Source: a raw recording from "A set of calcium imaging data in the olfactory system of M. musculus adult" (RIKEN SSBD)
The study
In vivo two-photon GCaMP imaging at several levels of the adult mouse olfactory system, comparing activity during nasal airflow (natural breathing, artificial sniffing or continuous flow) and during odors at several dilutions.

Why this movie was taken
It is one of many odor trials, not chosen for what it shows, and may be uneventful. It films the olfactory bulb of a living, tracheotomized mouse with GCaMP3 in mitral/tufted cells (dendrites in glomeruli, inferred). Odor: beta-citronellol 1:100 (dilution inferred from the file name). Artificial sniffing, one cycle per 0.6 s (inferred). Stimulus times are not recorded; onset at about 55 s is inferred from sampled trials of the series, and the offset is unknown. Both panels show the same 509 x 509 µm field, 1.99 µm per pixel. Left: fluorescence, fixed contrast, gamma 0.8, lightly smoothed. Right: dF/F against the mean of 48-53 s, 4 µm blur: black no change, red +30%, yellow +80%, white +150% or more, blue -25%, cyan -50%. 88 frames, 0.429 s apart, 39.9 to 77.3 s of an 81 s recording. A 3-frame running mean blurs timing; there is no motion or bleaching correction, and detector offset is not subtracted. Sniffs are not resolved; fast flicker or banding may be aliasing.

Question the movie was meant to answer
Does fluorescence change around the inferred odor time, and if so where, when and in which direction?

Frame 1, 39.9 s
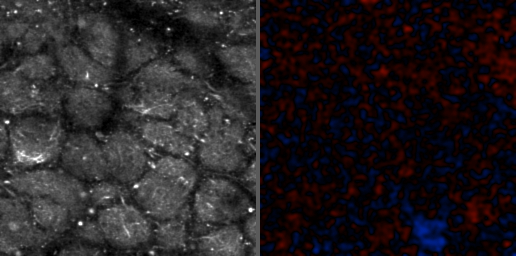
The mitral and tufted cells, the bulb's output neurons, are at rest before the inferred odor onset, with one glomerulus standing apart. Their GCaMP3-filled dendritic tufts pack into the rounded glomeruli seen here, mostly about 60-110 µm across, and brighter strands within some are probably thicker dendrites. The dark seams between them are probably periglomerular and other unlabelled cells, and the wider dark bands could be vessels.

In other work, sensory neurons expressing the same odorant receptor converge on one or a few glomeruli and release glutamate onto these tufts, while local interneurons inhibit both the sensory terminals and the tufts. Calcium entry then brightens GCaMP, so an odor appears as a pattern of excited and sometimes suppressed glomeruli. Airflow alone can also drive the tufts, because some sensory neurons respond to mechanical stimulation. In this tracheotomized mouse, artificial sniffing sets the airflow, and beta-citronellol will test which glomeruli respond above that background.

Most glomeruli now sit near their 48-53 s reference, with only fine-grained noise. One small glomerulus near the lower edge is coherently dimmer than its reference, and one at the upper right edge is slightly brighter. The dim one probably becomes more active by the reference period, so its ongoing activity may fluctuate without odor; a slow drift in focus is less likely to be confined to one glomerulus.

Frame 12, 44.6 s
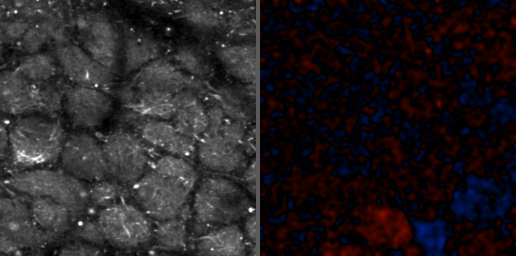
Before the inferred odor onset, individual glomeruli are already changing their activity, each on its own course. The small glomerulus near the lower edge returns close to its reference at about 42.5-43 s, then dims again. It is therefore fluctuating, rather than rising once toward the reference period as I suggested earlier. Its larger neighbour, which contains a thick branching dendrite, brightens unevenly and is now modestly but clearly above reference, while the rounded glomerulus on the other side dims from about 43.8 s.

Each change fills much of one glomerulus and adjacent ones move in opposite directions, so a general focus shift or bleaching is unlikely. The tufts within a glomerulus probably share excitation; in other work, sister mitral and tufted cells are coupled by gap junctions and local glutamate. Airflow-driven sensory input, intrinsic bursting or local inhibition could each set the pace, and sampling of unresolved sniffs may add to the apparent fluctuation. An odor response must stand out from this background.

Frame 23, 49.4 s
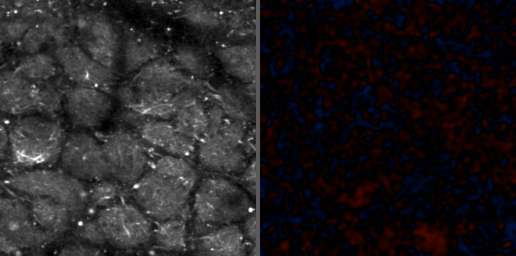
The same few glomeruli keep fluctuating before the inferred odor onset, while the rest of the bulb stays near reference. The large glomerulus with the branching dendrite loses its elevated calcium signal within about a second, then sits slightly below reference at 46.3-46.8 s. Its small neighbour stays dim until 46.3 s, recovers by about 46.8 s and is modestly above reference by 49.4 s, when its dendritic strands also stand out more. The rounded glomerulus beyond it remains dim until 46.8 s, then briefly brightens in part and settles.

The two neighbours are both low at 46.3 s, so their earlier opposite changes do not establish fixed mutual inhibition. Their tufts probably go through separate episodes of shared excitation, with the dips reflecting inhibition or simply less ongoing drive. The fast fall fits calcium clearance and GCaMP3 decay after a burst. A reference that includes active moments can make quiet tufts look suppressed, so weak odor-time dips here will need caution.

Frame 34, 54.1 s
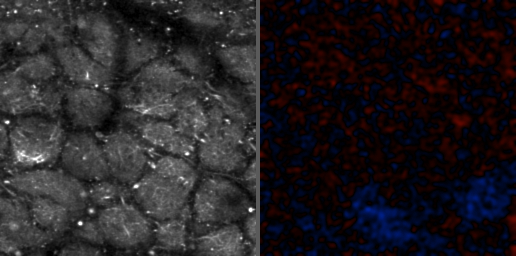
Just before the inferred odor onset, two glomeruli settle into a shared low-calcium state, about as long as the earlier dips but now overlapping. The small glomerulus near the lower edge goes first, dropping from about 6% above to 8% below reference between 49.4 and 50.6 s and then returning near it. The large glomerulus with the branching dendrite is slightly raised at 51.1 s. By 52.4 s, both it and the rounded glomerulus beyond the small one have dimmed, and both remain about 6-7% low at 54.1 s.

The small glomerulus between them is no longer clearly dim, so this is not a regional loss of signal. Their tufts have probably lost airflow-driven or intrinsic excitation together, perhaps with added inhibition from interneurons; chance overlap remains possible. Sniff aliasing alone would probably cycle rather than hold both low for nearly 2 s. The dip starts over 2 s before the inferred onset, so it is probably not odor suppression, though that timing is uncertain. Elsewhere, patchy slight rises at 54.1 s do not yet mark a clear response.

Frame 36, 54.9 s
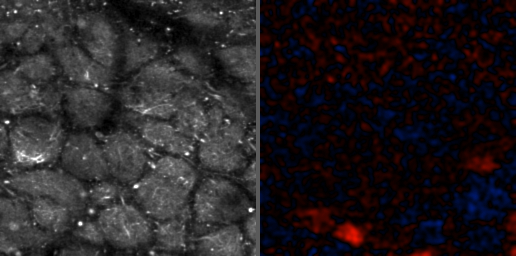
Mitral and tufted cells in a few previously quiet glomeruli are now being excited together, probably the start of the beta-citronellol response. At 54.5 s these tufts are still near reference. By 54.9 s calcium rises clearly in the small glomerulus beside the large one with the branching dendrite, to roughly 20-25%, and more weakly in part of the next glomerulus outward. A patch bordering the still-dim rounded glomerulus and one at the lower edge also brighten.

The rise within one frame, in separate patches near the inferred onset, fits odorant-receptor-specific sensory input better than a focus shift. Spontaneous bursts remain possible until the signal persists, and frame averaging may advance its apparent start slightly.

The large glomerulus recovers by 54.5 s, while the rounded one stays low and the small one between them dims again, by only about 3%. These glomeruli were already fluctuating, so new odor-driven inhibition is not established. A slight rise at the right edge predates this interval.

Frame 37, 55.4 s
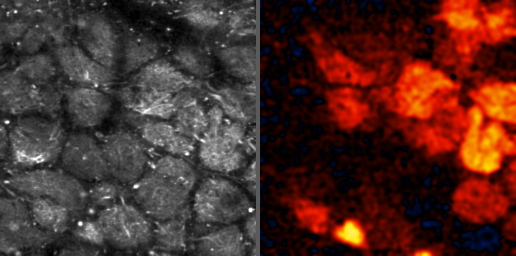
Beta-citronellol has probably now recruited a broad set of glomeruli, and their mitral and tufted cells are loading with calcium together. The early small glomerulus beside the large one with the branching dendrite climbs to about 90%. A cluster toward the upper right goes from near reference to roughly 40-60% in a single frame, while two toward the upper left rise to about 25%. The patch seen at 54.9 s was the leading edge of the strongest of these, and the rounded glomerulus beside it switches from dim to about 20% above reference.

The rise follows glomerular outlines and spares the central pair and most of the left side, which fits receptor-specific sensory input better than movement or focus change. So many glomeruli probably reflects a strong dose reaching lower-affinity receptors; a change in airflow at odor delivery could contribute. The small glomerulus near the lower edge is back at reference. One at the lower right corner is about 3% dim, too little to establish odor inhibition.

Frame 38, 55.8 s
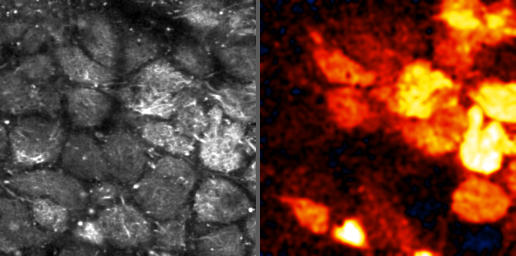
The mitral and tufted cells in the recruited glomeruli keep accumulating calcium, and the odor map sharpens rather than spreads. The early small glomerulus now reaches about 150% or more, and the strongest one toward the right approaches that at about 130%. The large glomerulus near the centre doubles from roughly 40% to 80%, its thick dendrites brightening with the finer tuft. The weaker area beside it rises to about 40-60%, with a fairly sharp border between them, so these are probably separate glomeruli with different receptor input. The rounded lower-right glomerulus also more than doubles, to about 50%.

Of the two upper-left glomeruli, the elongated one nearly doubles to about 40% and the rounded one gains less, to about 35%, while the central pair remains near reference. These unequal gains argue against a uniform optical change. Glutamate release is probably continuing, with calcium entering faster than it is cleared; GCaMP3's slow kinetics and frame averaging stretch the apparent rise. Weaker glomeruli may have lower-affinity input or stronger inhibition.

The lower-right corner glomerulus stays about 4% dim without clearly deepening, so odor inhibition there remains possible but unproven.

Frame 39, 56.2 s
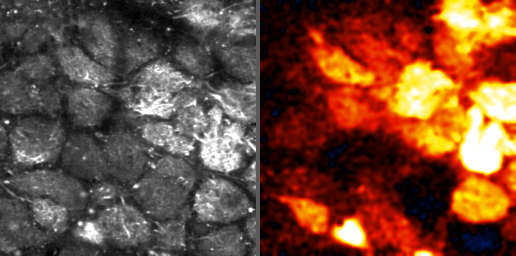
The odor-driven excitation is still building, and the mitral and tufted cells of two neighbouring upper-left glomeruli now separate in their responses. The elongated one climbs from roughly 40% to about 60% above reference, more at one end, while the rounded one just below it stays near 40%. The dark seam between them rises less than either, so scattered light or a focus shift would not easily explain the difference. The elongated glomerulus probably receives slower or more sustained receptor input, and its neighbour weaker input or earlier inhibition.

The large glomerulus near the centre rises past 100%, and the strongest one to the right now reaches the display limit, so any further gain there is hidden. The rounded glomerulus at the lower right also gains, to nearly 70%. The branching-dendrite glomerulus, so far known for its pre-odor fluctuations, climbs to about 25%, well above its earlier peaks, so it is probably recruited too. Calcium entry therefore still outpaces clearance in most recruited tufts.

The central pair stays near reference and the lower-right corner remains only mildly dim, so odor inhibition is still unproven. Faint rises among neighbouring glomeruli may be weak recruitment or out-of-focus signal.

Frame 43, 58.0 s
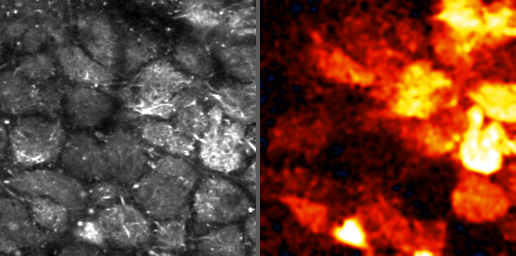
The mitral and tufted cells have passed the peak of their shared excitation, and each glomerulus now declines on its own course. In the rounded upper-left glomerulus, calcium falls from about 40% to 15% by 56.7 s and is near reference by 57.5 s, while its elongated neighbour fades gradually from about 60% to 40%. This supports a briefer drive or earlier inhibition in the rounded one, not just weaker input. The large central glomerulus falls to about 75% and the rounded lower-right one to about 45%. The strongest one to the right drops slightly below the display limit. The early small one remains at it, although its raw fluorescence shows that it has begun to decline too.

Such unequal decay argues against bleaching. Receptor-neuron adaptation, presynaptic inhibition or odor ending could each reduce the drive, and the unknown offset leaves these unresolved.

Meanwhile, the small glomerulus near the lower edge rises late to about 20-25% by 57.5 s, beside the branching-dendrite glomerulus at nearly 30%, and the lower-right corner one recovers. Both rises exceed their pre-odor peaks, so delayed or weak recruitment is likelier than spontaneous fluctuation; the corner's recovery is too small to interpret.

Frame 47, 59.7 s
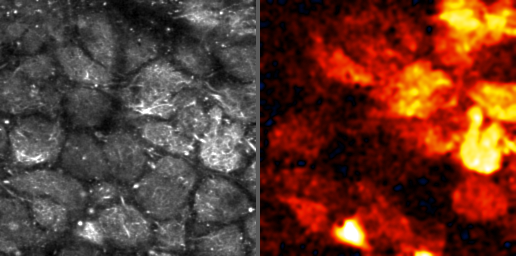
The mitral and tufted cells are still being driven, but the drive is weakening: calcium drains slowly from the recruited glomeruli while the odor map keeps its shape. The strongest glomerulus to the right falls from about 140% to 110%, with a few brighter spots persisting in its tuft. The large central one slips to about 60%, and the rounded lower-right one from about 45% to 25-30%. The early small glomerulus is still mostly at the display limit, but its raw fluorescence is falling as well.

Earlier, the small GCaMP3 rise in the branching-dendrite glomerulus disappeared within about a second, so indicator decay alone would probably not leave this much signal. Continuing but reduced receptor input is more likely, through receptor-neuron adaptation or presynaptic inhibition; lingering odor after valve closure is also possible.

The small glomerulus near the lower edge fades partway back to about 13%, so its late rise was brief, though larger than its pre-odor swings. The thick-dendrite glomerulus at the left edge holds steady near 15%, a weak but sustained response. The central pair stays near reference, with no clear odor inhibition.

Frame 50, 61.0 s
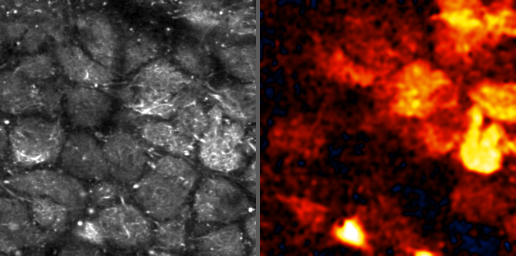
Excitation keeps withdrawing unevenly, so the response is narrowing to the glomeruli that were driven hardest. In the rounded lower-right glomerulus, calcium in the mitral and tufted cell dendrites falls steadily from about 27% to 16%, a loss of some 40%. Its bordering neighbour, the strongest one, loses only about a tenth and is near 100%, while the large central one drifts down to about 55%. The early small glomerulus remains largely at the display limit, with a slow loss that the limit mostly hides. Uniform odor loss would not easily explain such different rates; high-affinity receptor input probably outlasts weaker input, although cells can also differ in calcium clearance. In other work, glutamate input onto these dendrites itself varies from brief to sustained between glomeruli given the same odorant (PMC8059884).

The small glomerulus near the lower edge returns close to reference, and the lower-right corner one dims again by about 3%. The large glomerulus left of the rounded one shows dark patches, but as a whole it stays at reference. Interneurons driven by the active glomeruli could suppress such tufts, but dips this small are within the pre-odor fluctuations, so odor inhibition remains unproven.

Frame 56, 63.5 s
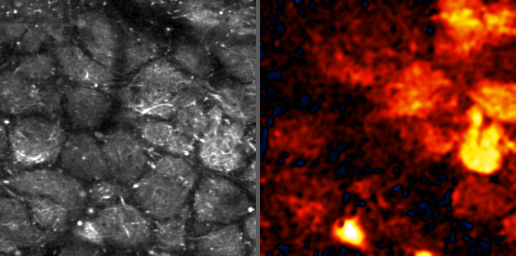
The odor-driven excitation settles into a slow decline, with weaker glomeruli losing drive faster than the strongest. In the large central glomerulus, calcium in the mitral and tufted cell dendrites drifts from about 55% above reference to 40%, and the elongated upper-left one fades from about 28% to 19%. The strongest, to the right, holds near 100% until about 62 s and is near 90% by 63.5 s. The early small one now slips below the display limit in part, to about 130% on average. So gradual a loss over more than two seconds again points to continuing receptor input rather than residual indicator signal; lingering odor remains possible.

The rounded lower-right glomerulus stops falling after 61.4 s and regains slightly, from about 11% to 17%, so its decline was not a simple washout. The corner glomerulus below it returns close to reference by 63.5 s while the strongest one stays active, which weakens the case for steady lateral inhibition from it. The branching-dendrite glomerulus brightens modestly to about 16% around 62.3 s and fades by 63.1 s, while the small one beside it near the lower edge stays close to reference. These tufts probably combine weak odor drive with their own ongoing fluctuations.

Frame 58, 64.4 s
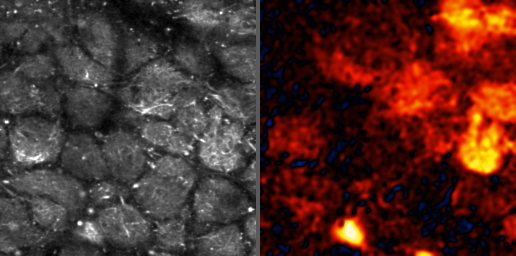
The shared excitation starts to give way again, now in strong and weak glomeruli together. In the strongest glomerulus, calcium in the mitral and tufted cell dendrites falls from about 90% above reference to roughly 75%, with its brighter spots fading but its outline intact. Its neighbour toward the upper right slips from about 57% to 46%, the large central one loses a little more, to about 34%, and the rounded lower-right one drops from 17% to about 8%, so its recent regain was brief. The early small glomerulus declines too, from about 133% to 120%, though proportionally less.

This near-synchronous loss is steeper than the preceding decline and fits a common fall in receptor input, possibly odor ending, better than adaptation at separate rates. Small field-wide dimming is unlikely, because a thick-dendrite glomerulus at the left edge holds or slightly gains at about 15% and unresponsive glomeruli do not darken. One second cannot establish offset.

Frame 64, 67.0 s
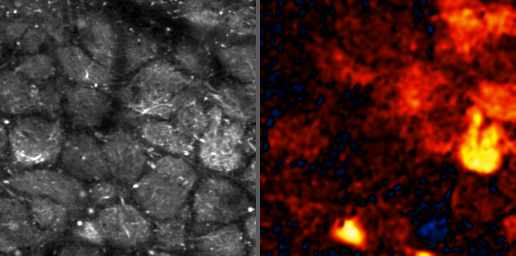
The odor-driven excitation diverges again. The strongest glomerulus holds and slightly regains calcium, reaching nearly 90% above reference around 66.6 s, while weaker tufts keep losing it. Its neighbour toward the upper right slips to about 40%, the large central one to roughly 30%, and the thick-dendrite glomerulus at the left edge eases to about 11%. The early small glomerulus also keeps draining, from about 120% to 110%. My suggestion at 64.4 s of a common fall in receptor input, possibly odor ending, is therefore weakened; persistent high-affinity input with adaptation or inhibition elsewhere fits better, though lingering odor remains possible.

The small glomerulus near the lower edge dims coherently from about 66.1 s and is roughly 5% below reference. Its tufts have probably lost ongoing drive or come under interneuron inhibition. It dipped at least as far before odor and its neighbours do not follow, so this looks local and probably spontaneous; delayed odor suppression remains unproven.

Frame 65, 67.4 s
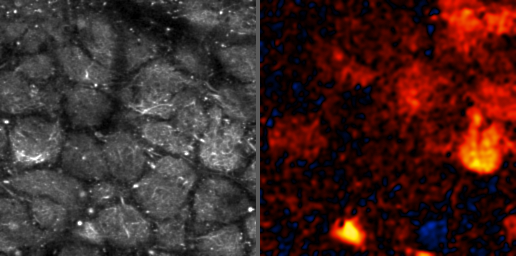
The strongest glomerulus now loses excitation abruptly, after holding through most of the plateau. Calcium in its mitral and tufted cell dendrites falls from about 84% above reference to 57% in one frame, across the whole tuft, with its outline intact. The early small glomerulus drops with it, from about 110% to 86%, so it shares the loss. The neighbour toward the upper right falls from about 41% to 25%, and the large central glomerulus weakens to about 22%. The thick-dendrite glomerulus at the left edge holds or gains a little, so a field-wide dimming or focus shift is unlikely.

Calcium clearance is now probably outpacing entry as receptor input drops. This revives odor ending as an explanation, but the similar fall at 64.4 s partly reversed, and a skipped or unevenly sampled sniff could also contribute; the next second or two should separate these. The small glomerulus near the lower edge remains slightly dim, about 8% below reference, and the fall elsewhere leaves its slow course unchanged.

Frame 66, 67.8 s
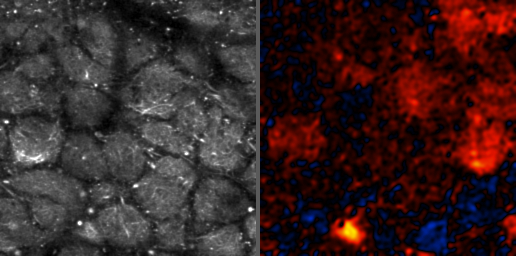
Excitation is now collapsing across most of the recruited glomeruli, so the fall at 67.4 s was not a single-frame dip. In the strongest one, calcium in the mitral and tufted cell dendrites halves again, from about 57% above reference to 29%, leaving a few brighter strands. Its neighbour toward the upper right falls to about 14%, and the large central one fades less, to 16%. The early small glomerulus keeps falling too, to about 64%, with a brighter core.

The strongest tuft has lost about two thirds of its signal in under a second, similar to the pre-odor clearance rate. Receptor input has therefore probably been largely withdrawn, making odor ending the leading explanation, although a change in airflow remains possible. The thick-dendrite glomerulus at the left edge holds, which argues against optical loss.

The glomerulus just below the strongest one dips about 3% below reference in patches, and the one just outward of the early small glomerulus does the same, perhaps from lingering interneuron inhibition or reduced ongoing drive; one frame cannot establish which.

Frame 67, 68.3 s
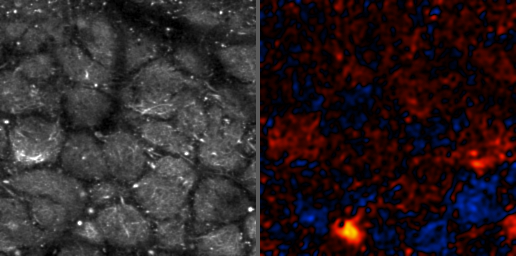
The odor-driven excitation is nearly gone from the right side of the bulb, and some tufts now swing below their pre-odor level. Calcium in the strongest glomerulus's mitral and tufted cell dendrites falls from about 30% above reference to 15%, with a few brighter spots along its lower edge. The large central glomerulus and those toward the upper right drop to about 6% or less. This continued, shared fall strengthens odor ending as the explanation, though an airflow change remains possible.

The rounded lower-right glomerulus, itself excited earlier, now dims coherently to about 8% below reference, and the excited glomerulus just outward of the early small one is about 7% below. Their tufts are probably undershooting as receptor input ends, through loss of ongoing drive, after-hyperpolarization or lingering interneuron inhibition. In other work, odor-evoked suppression of these cells is nearly always matched by reduced glutamate input (PMC8059884), which leans toward lost drive; the lower-right glomerulus's pre-odor fluctuations leave this unsettled.

The early small glomerulus falls only slightly, to about 60%, so its fast loss has slowed, suggesting persistent excitation or slow calcium clearance. The left-edge thick-dendrite glomerulus also largely holds, arguing against general signal loss.

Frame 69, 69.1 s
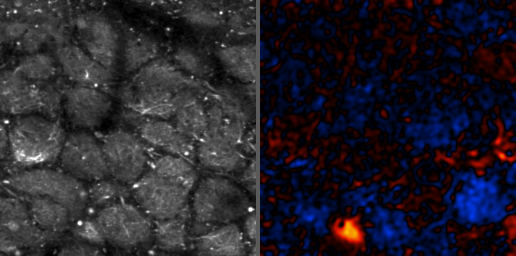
The odor-driven excitation has now drained from most of the bulb, and many mitral and tufted cells settle at or slightly below their pre-odor calcium level. The interior of the strongest glomerulus is within a few percent of reference by 69.1 s, leaving only curved strands and spots along its margins about 20-40% above it. These are probably thicker dendrites clearing calcium more slowly; the tissue has slid sideways by less than 1 µm, too little to produce them.

The rounded lower-right glomerulus deepens to about 15% below reference, and three other previously recruited ones also undershoot: the area beside the strongest by about 7%, the glomerulus outward of the early small one by 10%, and the branching-dendrite one by 8%. Glomeruli that were never excited, including the central pair, stay at or slightly above reference, so this follows prior excitation rather than field-wide dimming. It favors lost ongoing drive, after-hyperpolarization or post-odor inhibition. The left-edge thick-dendrite glomerulus now loses most of its signal as well, probably as its weak, sustained drive ends.

The early small glomerulus still holds roughly 55%, so its excitation or clearance outlasts the rest. The small glomerulus near the lower edge partly recovers.

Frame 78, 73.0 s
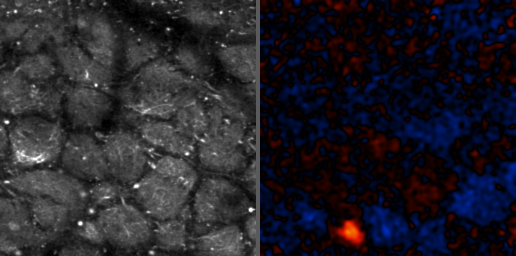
The bulb is returning slowly toward its resting state, with several glomeruli still carrying an after-effect of the odor. In the strongest glomerulus, the bright marginal strands fade mostly by 70.4 s and leave only small spots, which fits late calcium clearance from thicker dendrites. The early small glomerulus drains from about 55% to 40% over nearly 4 s, far slower than its neighbours did. Its mitral and tufted cells are probably still weakly driven, by lingering odor or self-sustaining local excitation, or they clear calcium slowly.

In the rounded lower-right glomerulus, the undershoot eases from about 15% to 8% below reference. A dip this long outlasts the fast falls seen earlier, so lasting inhibition or reduced ongoing drive is more likely than indicator kinetics. Its large left-hand neighbour meanwhile rises slightly above reference, which argues against general dimming.

The branching-dendrite glomerulus, its neighbour outward of the early small one, and the area beside the strongest stay about 6-8% low throughout. For the branching-dendrite glomerulus this is longer than its pre-odor dips, so it is probably an after-effect too. The small glomerulus near the lower edge returns to reference at 70 s and dims again, resembling its pre-odor fluctuations.

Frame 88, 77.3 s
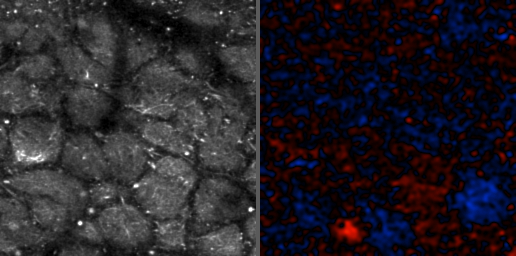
The bulb has mostly returned to rest, but two opposite after-effects of the odor outlast the recording shown here. In the early small glomerulus, calcium in the mitral and tufted cell dendrites keeps draining, from about 40% above reference to roughly 23%, which fits lingering weak drive or slow clearance. The rounded lower-right glomerulus stays about 10-13% below reference, so the easing I described at 73.0 s did not continue. The branching-dendrite glomerulus, also excited earlier, remains about 6-10% low. Lasting inhibition or lost ongoing drive remains likelier than indicator kinetics, although a slow baseline change is possible.

The small glomerulus near the lower edge sinks to about 14% below reference near 75 s, somewhat deeper than its pre-odor dips, then is about 5% above it by 77.3 s. Such a swing probably means that local fluctuation has resumed there independently of the odor. The large glomerulus above it also brightens to about 6% from 76 s, perhaps with renewed airflow-driven or intrinsic excitation; such opposite local changes argue against general dimming.

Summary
Olfactory sensory neurons sharing a receptor converge on glomeruli, where glutamate excites mitral and tufted dendrites while interneurons restrain them; GCaMP3 reports the resulting calcium. From 39.9 to 54.5 s most tufts stayed near reference, but a few glomeruli near the lower edge rose and fell independently by up to about 9%. At 54.9-56.2 s calcium rose across many glomeruli, mainly on the right, while the central pair and much of the left side changed little. The strongest and early small glomeruli reached the display limit (+150%).

Responses then diverged. The rounded upper-left glomerulus was near reference by 57.5 s, whereas the strongest fell slowly to about +100% at 61 s and was still near +85% at 67 s; the early small one declined alongside it to about +110%. That probably reflects continuing receptor input, shaped by adaptation and inhibition. From 67.4 to 69.1 s excitation collapsed in most glomeruli, probably because the odor ended. By 77.3 s most were near reference, while the early small glomerulus remained about 23% raised and the rounded lower-right one about 10% depressed.

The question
The movie answers this clearly for increases and partly for decreases. Fluorescence rises around the inferred onset in separate glomeruli: 39.9 s shows mostly resting tissue, 55.4 s the recruited pattern, 61.0 s its unequal persistence, 67.4 s its decline and 77.3 s near-recovery. The glomerular outlines, differing time courses and steady unresponsive glomeruli argue against focus shift or bleaching, and sideways drift stayed under 1 µm. Two sibling trials of the same field repeat this map, with onset near 55 s and collapse near 67-68 s, which supports a stimulus of about 12 s. Suppression during odor is unproven, because the 2-4% corner dip is close to pre-odor fluctuation. The later undershoot is clear, about 15% at its deepest, but its cause is not. Without recorded valve times or a blank-air trial, attribution to beta-citronellol is probable, and odor ending near 67 s remains an inference.

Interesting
1. The early small glomerulus falls with the rest at 67-68 s but then drains far more slowly, still about 23% above reference at 77.3 s, and about 10-20% in the sibling trials. High-affinity receptors may detect lingering odor, or its cells may sustain firing or clear calcium slowly. Some glomeruli receive glutamate input that returns slowly after odor offset in other work (PMC8059884). The persistence is clear, the cause uncertain. Dilution series with measured odor concentration and sensory-terminal imaging could separate these.

2. The rounded lower-right glomerulus goes from nearly +70% to a dip of about 8-15% lasting from 68.3 s to the end, and three other excited glomeruli undershoot less. This could be lasting inhibition, after-hyperpolarization or lost airflow drive. The same undershoots recur in both sibling trials while unexcited glomeruli stay level, so they probably follow the odor response. Longer recordings, no-airflow trials and local GABA-receptor block would test the cause.

3. The rounded upper-left glomerulus responds briefly while its elongated neighbour persists, again in all three trials. Faster receptor adaptation or stronger local inhibition could explain this. Dual imaging of sensory-terminal glutamate release and mitral/tufted calcium, with inhibitory blockade, could locate its origin.

